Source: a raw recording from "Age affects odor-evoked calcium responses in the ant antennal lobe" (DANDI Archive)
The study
The authors image calcium in the antennal lobe of living clonal raider ants (Ooceraea biroi) during exposure to general odorants, alarm pheromones or paraffin oil solvent, to ask whether odour coding differs between young, nurse-like and older, forager-like ants.

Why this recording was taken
It is one of many ant and odour trials, not chosen for what it shows. The ant is a 20-day-old clonal line B worker (young group), given 48% v/v ethanol, a general odorant, triggered from 2.4 to 7.4 s. GCaMP6s (brighter when calcium rises) is in Orco-positive olfactory sensory neurons, whose axons end in the glomeruli. Right antennal lobe; up lateral, right anterior. Two-photon volumes every 1.21 s; 40 frames, 0 to 47.18 s. Top: mean of 4 planes 25-70 µm deep; bottom: 4 planes 85-130 µm deep; glomeruli outside these planes are missed. Left: fluorescence. Right: dF/F against the first 3 volumes (dark grey no change, brighter a rise, black a fall). Pixels 0.385 µm. Planes are aligned in x and y only; depth motion can cause flicker or mottling, and bleaching, slow dimming, is uncorrected.

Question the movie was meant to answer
Does calcium in the sensory axons of this young ant's antennal lobe change around the ethanol stimulus, and if so where, when and for how long?

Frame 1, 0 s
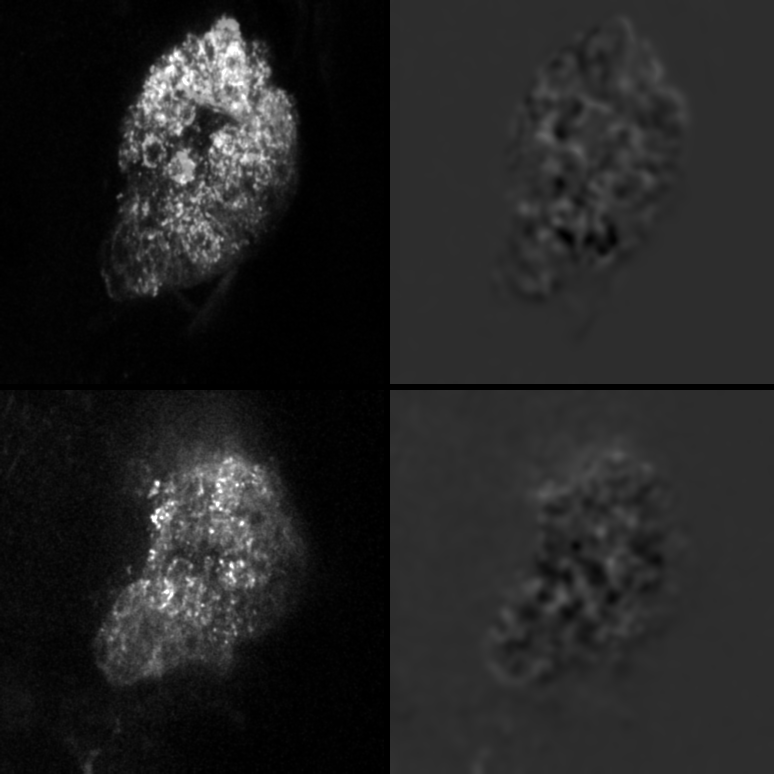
The antennal lobe is the ant's first olfactory relay, and here only its input is labelled: axon terminals of Orco-positive sensory neurons from the antenna. In insects generally, neurons sharing a receptor converge on the same glomerulus. Odorant opens receptor-Orco channels in the antenna, spikes travel down the axons, and calcium enters the terminals to drive transmitter release onto projection neurons and local interneurons. GCaMP6s reports that calcium step, so an odour should appear as a set of brightening glomeruli. Clonal raider ants have about 500 glomeruli, and the trial asks which of those sampled, if any, ethanol recruits in a young worker.

The odour is still 2.4 s away, so the terminals are at rest. Resting GCaMP6s already outlines packed, granular glomeruli in the superficial planes, some of them rings with dim cores, suggesting that terminals there concentrate at the rim. One compact glomerulus beside the dark central gap is especially bright, which could mean more indicator, denser axons or higher resting calcium. Deeper, a smoother, dimmer region fills the posterior-medial end. The dF/F shows only fine mottling, with scattered falls that do not fill glomeruli; slight depth motion is likelier than inhibition, particularly as this volume belongs to its own baseline.

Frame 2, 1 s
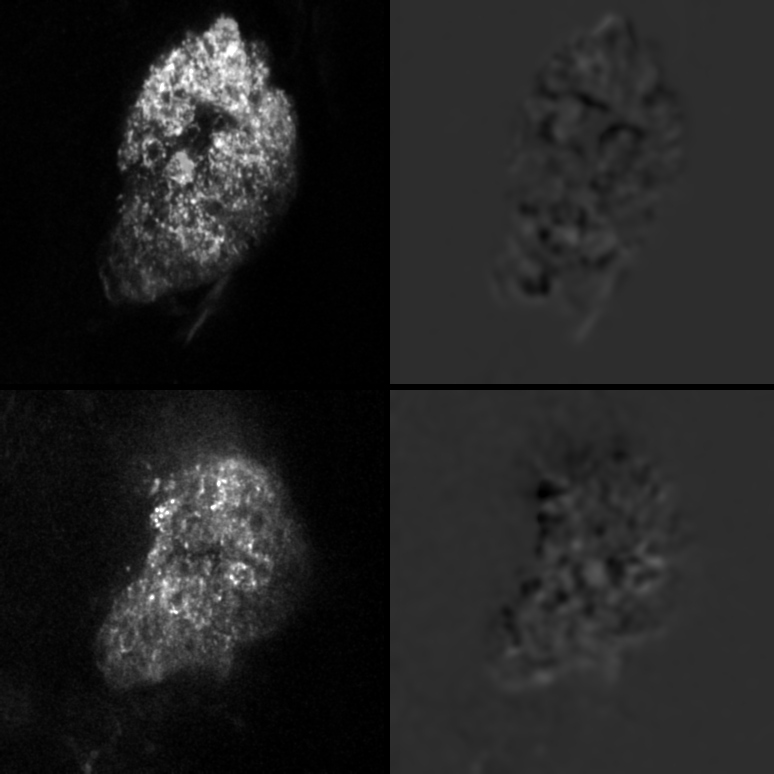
The sensory terminals are still unstimulated, with ethanol about 1.2 s away, and no glomerulus shows a convincing calcium rise. What changed is mostly which tissue is being sampled. In the deep planes, the smooth posterior-medial region now looks granular, while dF/F falls along the lobe's posterior margin and rises weakly along its medial margin. Opposed changes at the edges fit a small movement of the brain, perhaps from muscle activity or haemolymph pumping in the living ant, better than axons switching on or off. A thin process beyond the medial edge also comes into focus in the superficial planes; it could be a labelled axon bundle or an autofluorescent trachea.

One small round patch near the centre of the deep lobe is slightly brighter. Spontaneous firing could do this, but the rise is no larger than the surrounding mottling. An ethanol response will therefore need to fill a glomerulus and persist across volumes.

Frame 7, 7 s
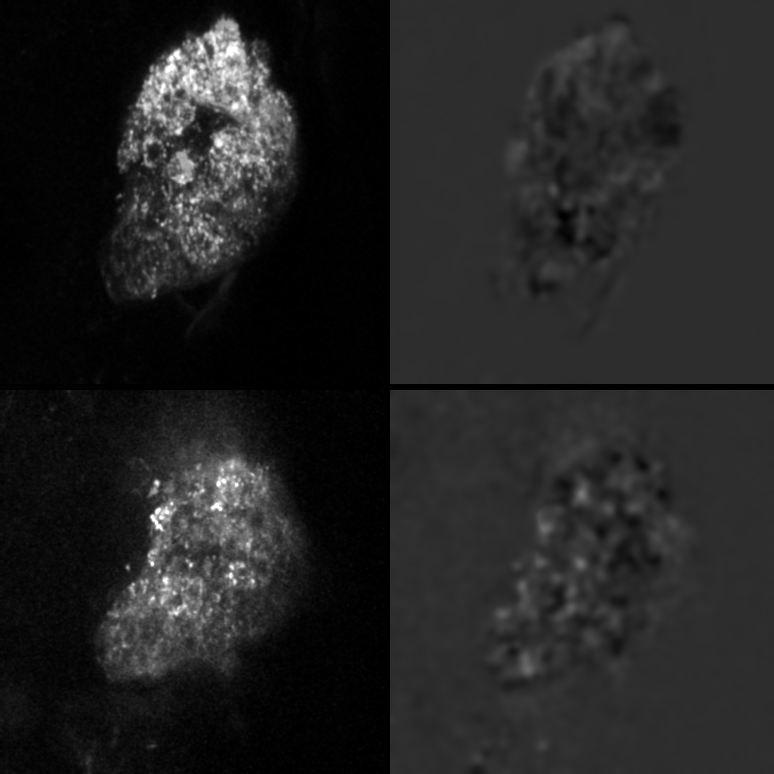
Ethanol may be reaching the sensory terminals only late in the pulse. Through 6 s no group of terminals clearly stands out as responding, but in the 7 s volume several brighten. A small lateral patch of the deep lobe jumps to about 26% above baseline from no change at 6 s, and a central deep group rises by nearly 10%. Superficially, the lateral sector gains while the anterior lobe dims, and a strip on the posterior edge, rising since 5 s, continues. The trigger is not the arrival of odour at the antenna, and in another ethanol trial on this ant the superficial lateral sector brightens from 6 s, so the delay is plausible.

Movement is the main alternative. The medial process, bright at 5 to 6 s, fades and appears forked at 7 s, and a compact superficial posterior-medial fall that began at 4 s eases with it, so depth changed in that same volume. A cluster of bright terminals on the deep posterior margin had already risen by 4 s while terminals just lateral to it darkened, which a bright edge moving through the planes explains better than odour. The 7 s rise is a candidate response if it lasts.

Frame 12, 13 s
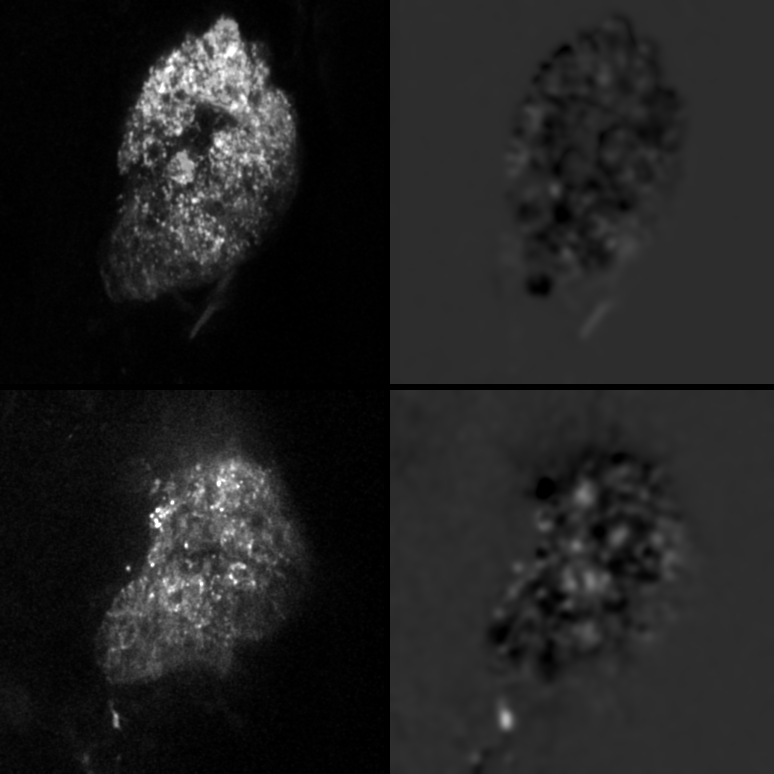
The sensory terminals now carry a weak rise that outlasts the ethanol trigger, the likeliest odour response in this trial. The deep lateral patch peaks about 38% above baseline at 8 s and is still 27% up at 13 s, while the central deep group stays some 10 to 18% up. Superficially, the lateral sector peaks at 8 s, 8% above baseline while the anterior lobe is 9% below, and is back at baseline by 11 s; the posterior-edge strip peaks near 26% and subsides slowly. With slow dimming allowed for, clear deep rises far outnumber clear falls, unlike the paired changes expected from displacement alone.

Another ethanol trial on this ant raises the same superficial lateral sector and posterior edge at the same time, and its deep rise peaks at 10 to 12 s. Persistence after the trigger is therefore no argument against odour; lingering vapour, continued firing or slow calcium clearance could cause it, and some fly sensory axons also give prolonged responses (PMC5960692).

Movement still mixes in. The medial process sharpens at 8 s, fades by 11 s and returns at 12 to 13 s; the deep posterior margin breaks into rises and falls; and the superficial posterior-medial fall persists. The spot appearing medial to the deep lobe at 13 s lies outside the glomeruli.

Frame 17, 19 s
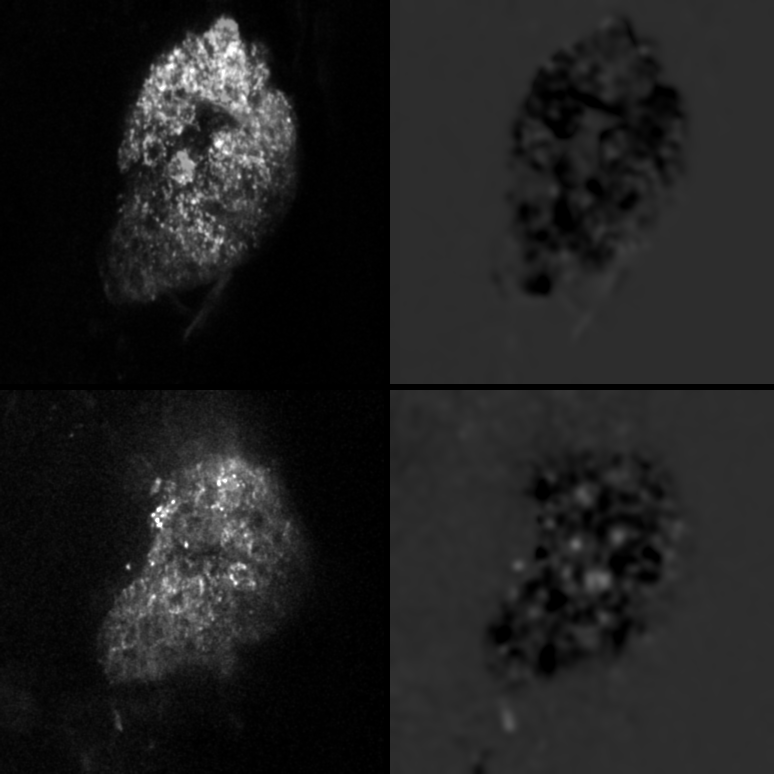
The deep sensory terminals lose their weak rise together. The lateral patch, still about 26% above baseline at 15 s, drops to 10% by 16 s and stays near there to 19 s, and the central group falls from 14% at 13 s to baseline by 18 s, leaving a compact bright core. A shared decline over several seconds is what axons should show as odour-driven calcium clears, and it strengthens the reading that ethanol weakly recruited them. The superficial posterior-edge strip also falls below its baseline by 16 s.

The decay cannot be measured cleanly, because bleaching and displacement lower everything. Falls deepen through the superficial glomeruli, from about 7% on average at 13 s to 13% at 19 s, and a dark line follows the lateral rim of the central gap, as expected if that edge moved. Presynaptic inhibition by local interneurons could lower terminal calcium, but this patchy decline is more likely motion plus bleaching. The compact core lies beside persistent falls, so displaced tissue may account for it. The spot medial to the deep lobe is bright until 15 s, then abruptly faint, which again suggests movement through the planes.

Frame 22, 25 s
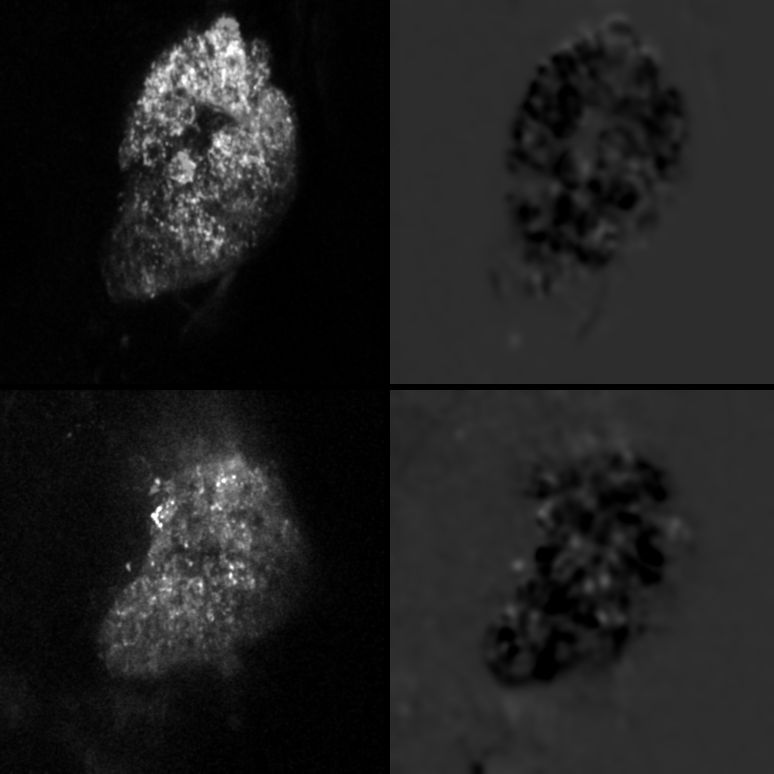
The weak rise in the deep sensory terminals is over, and no new coordinated calcium change follows 14 to 18 s after ethanol ended. The lateral patch, still about 10% above baseline at 22 s, returns to its starting level by 23 to 24 s, as expected if odour-driven calcium has cleared, although dimming helps pull it down. The central core fades, partly returns at 23 to 24 s, then dims again, while a pair of small spots medial to it rises at 21 s and weakens by 25 s. Late, out-of-step flicker in neighbouring terminals could include spontaneous firing, but it no longer looks like one shared response.

Movement of the living brain explains more of what remains. The superficial posterior-medial fall, steady through 24 s, vanishes within one volume at 25 s, just as the nearby process switches from brighter to darker than baseline. Terminals released from inhibition would not take that process with them. The spot medial to the deep lobe flares at 21 to 22 s, then disappears. Widespread falls persist, consistent with displacement plus bleaching.

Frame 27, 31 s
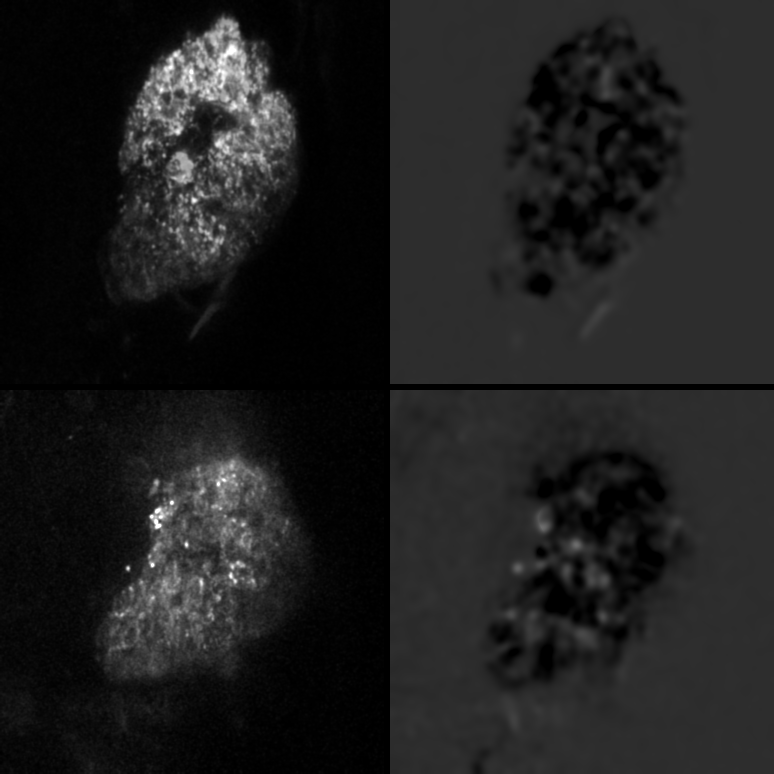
The sensory terminals show no renewed odour response 20 to 24 s after ethanol ended; their main fluctuations follow the moving brain. In the superficial lobe, the medial process goes from darker than baseline at 25 s to bright at 27 s, faint at 28 s, bright at 29 s, faint at 30 s and bright again at 31 s. The central gap's rim darkens sharply at 27 and 31 s, two of the volumes in which the process is sharp. Haemolymph pumping or muscle contraction could cause this, but one volume per 1.21 s is too slow to give the true rhythm.

The deep central core returns at 27 s, dims with the process at 28 s, then stays raised from 29 to 31 s with patches beside it. That could be spontaneous axon firing, but an adjacent fall deepens through 30 s, favouring displacement. The superficial posterior-medial fall that vanished at 25 s is back as a compact spot, so it was not lasting release from inhibition. A speck medial to the deep lobe flares only at 30 s, outside any glomerulus.

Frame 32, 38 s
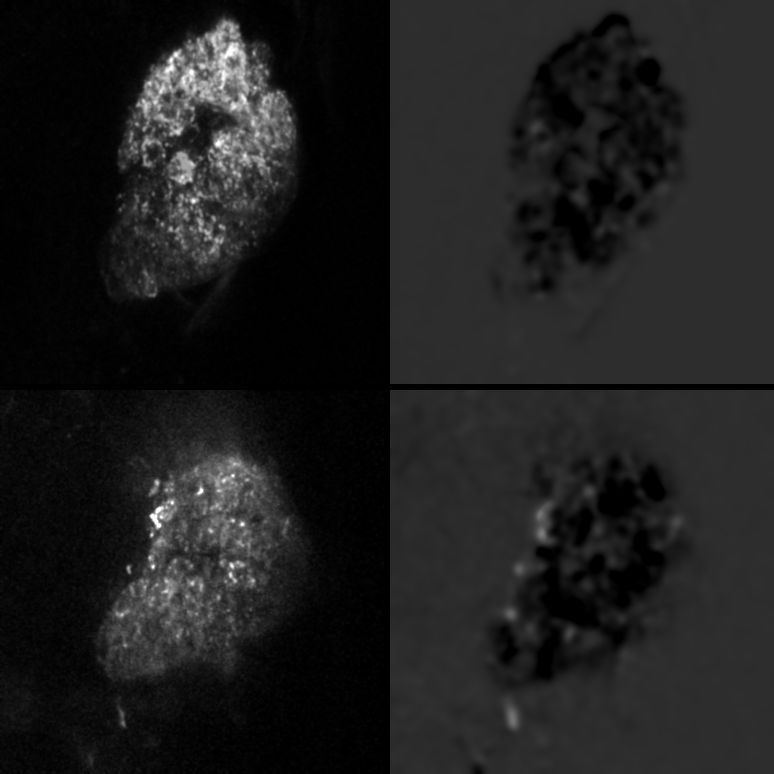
The sensory terminals are still following the moving brain, with no renewed odour response 25 to 30 s after ethanol ended. The superficial posterior-medial fall, compact at 31 to 33 s, breaks up at 35 s, in the same volume that a rim-labelled glomerulus beside the compact bright one briefly drops out of the planes. By 38 s a small ring of bright terminals stands in the fall's place, near its baseline brightness. The medial process, sharp at 33 s, drops slightly below baseline at 36 and 38 s, the pairing also seen at 25 s. That fall was therefore probably a rim-labelled glomerulus leaving the planes rather than axons being inhibited.

In the deep lobe, the central core and its neighbours fade by 33 s, return weakly, and are gone by 36 s, while falls there stay broad. Terminals along the posterior margin, which rose at 4 to 7 s, are raised again through 38 s. Because this edge brightens as much this late without odour, its early rise is weak evidence for ethanol. The spot medial to the lobe flares at 33 to 34 s, dims, and returns at 38 s, outside any glomerulus.

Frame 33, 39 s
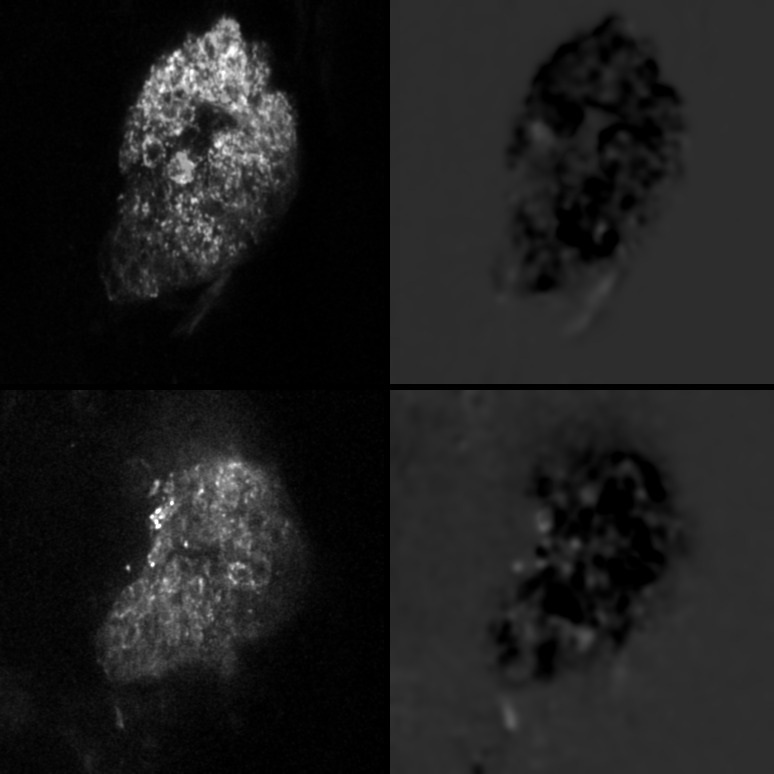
The sensory terminals show no renewed odour response about 32 s after ethanol ended, and this single volume step bears out the movement reading. As the medial process swings from just below baseline to clearly above it, the small superficial ring of terminals at the posterior-medial end dims and the compact fall there returns. That is the pairing expected if a rim-labelled glomerulus leaves the planes as the process enters them; renewed inhibition of its axons would not also sharpen the process.

The deep planes shift in the same step. Terminals along the posterior margin lose about half of their rise, while a ring-shaped glomerulus in the anterior half becomes distinct where only speckles stood, without a matching glomerulus-sized rise in dF/F. Its rim is therefore probably coming into the planes rather than gaining calcium. A small medial patch brightens beside a broad, dark fall; spontaneous firing is possible, but opposed neighbours favour displacement.

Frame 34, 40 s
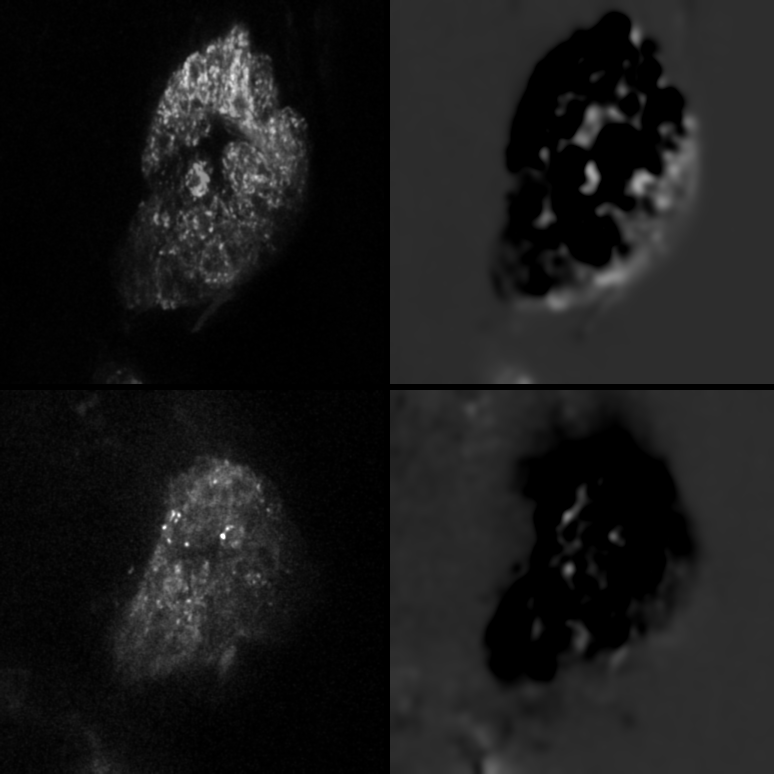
The brain makes its largest movement in these frames, about 33 s after ethanol ended, and the sensory terminals show no odour response. Within one volume the superficial lobe shifts anteriorly and slightly medially, and different glomeruli enter the planes. A large round one stands out anterior to the central gap, a rim-labelled one appears near the medial margin, and the small posterior ring is lost. The compact bright glomerulus becomes a crescent around a dim core. Calcium can brighten or dim terminals, but it cannot redraw glomerular outlines.

The anterior-medial rise follows the lobe's leading edge, so it is displacement rather than recruited axons. The deep terminals darken almost throughout and lose their ring, which fits tissue leaving the planes better than lobe-wide inhibition. Labelled tissue also appears beyond the medial edge. A muscle contraction probably caused the jolt. The medial process dims while the posterior-medial fall stays, so their earlier pairing does not hold for this movement.

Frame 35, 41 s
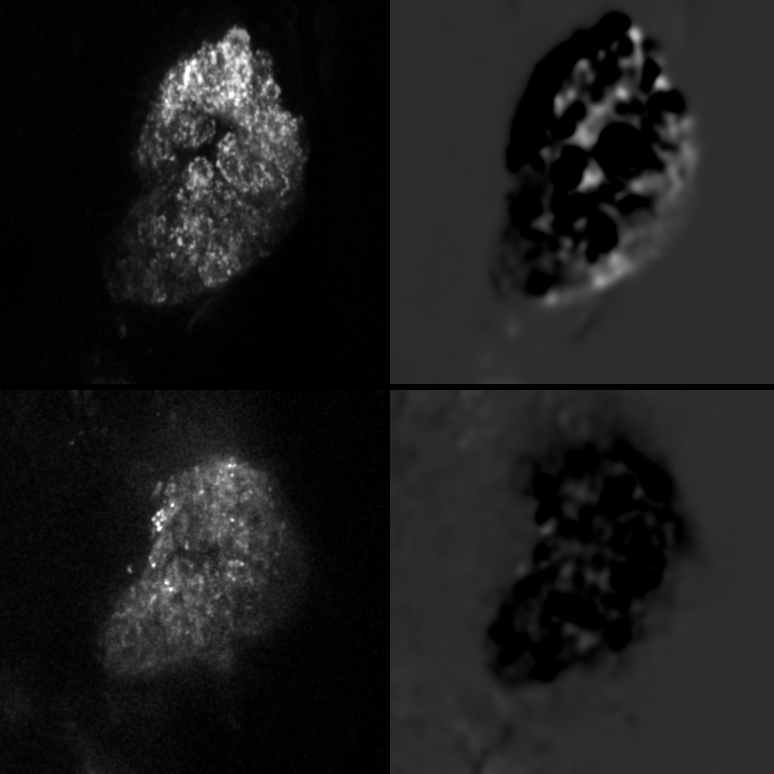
The brain is only partly recovered about 34 s after ethanol ended, and the sensory terminals show no odour response. The deep lobe, including the bright spots on its posterior margin, is already back close to its earlier position, but the superficial lobe remains roughly 4 µm anterior and 4 µm medial of where it was, having moved back only slightly, and the anterior-medial rise remains. The two depths settling at different speeds suggests that the tissue tilted or deformed as well as shifting.

The planes also cut the glomeruli differently. The compact bright glomerulus closes from a crescent into a rounder patch, the large one anterior to the central gap now shows a bright rim, and another appears just lateral to the gap. Rim-concentrated axon terminals would give these changing outlines as depth shifts, without any change in calcium.

The deep terminals brighten somewhat within this volume, and their near-uniform fall breaks into mottling, though most stay below baseline. Such rapid partial reversal alongside movement again disfavours lobe-wide inhibition. The labelled tissue beyond the medial edge almost vanishes, so it was only briefly in the planes.

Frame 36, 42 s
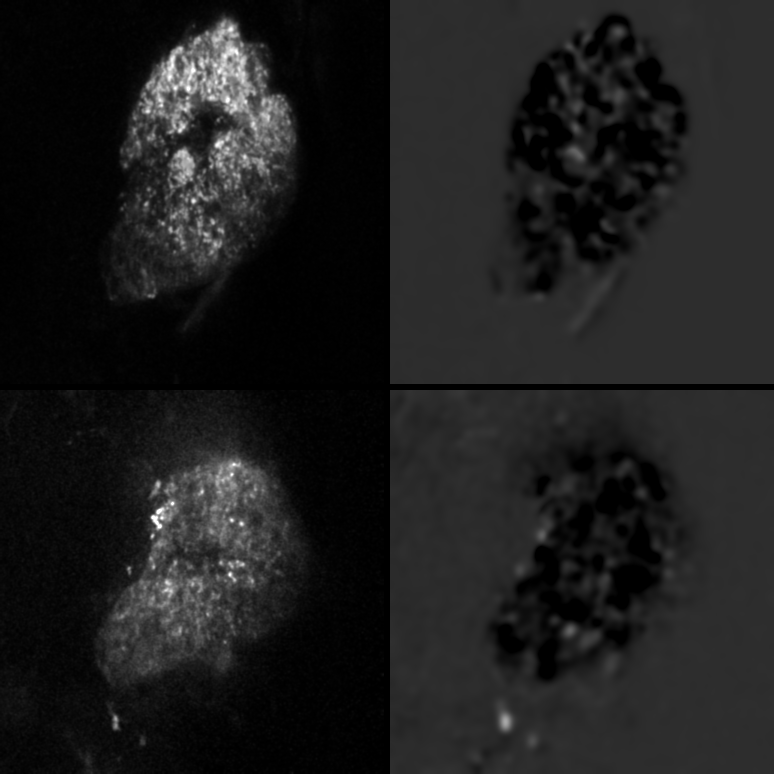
The brain springs back from its jolt about 35 s after ethanol ended, and the sensory terminals return to roughly their earlier arrangement without an odour response. The superficial lobe moves posteriorly, the large glomerulus anterior to the central gap loses its distinct outline, and the gap reopens. The compact bright glomerulus is filled again. The medial process rises above baseline as the whole anterior-medial rise disappears and the continuous fall along the posterior-lateral margin breaks into mottling. Such opposite changes on opposite sides, reversing together within one volume, confirm displacement; separate calcium changes in many axons would be unlikely to match the lobe's movement so closely. Elastic recoil after a muscle contraction is a plausible cause.

Recovery is incomplete: falls still pepper both depths, probably from residual depth offset plus bleaching. The deep terminals brighten only slightly, while the spot medial to them flares again, outside any glomerulus.

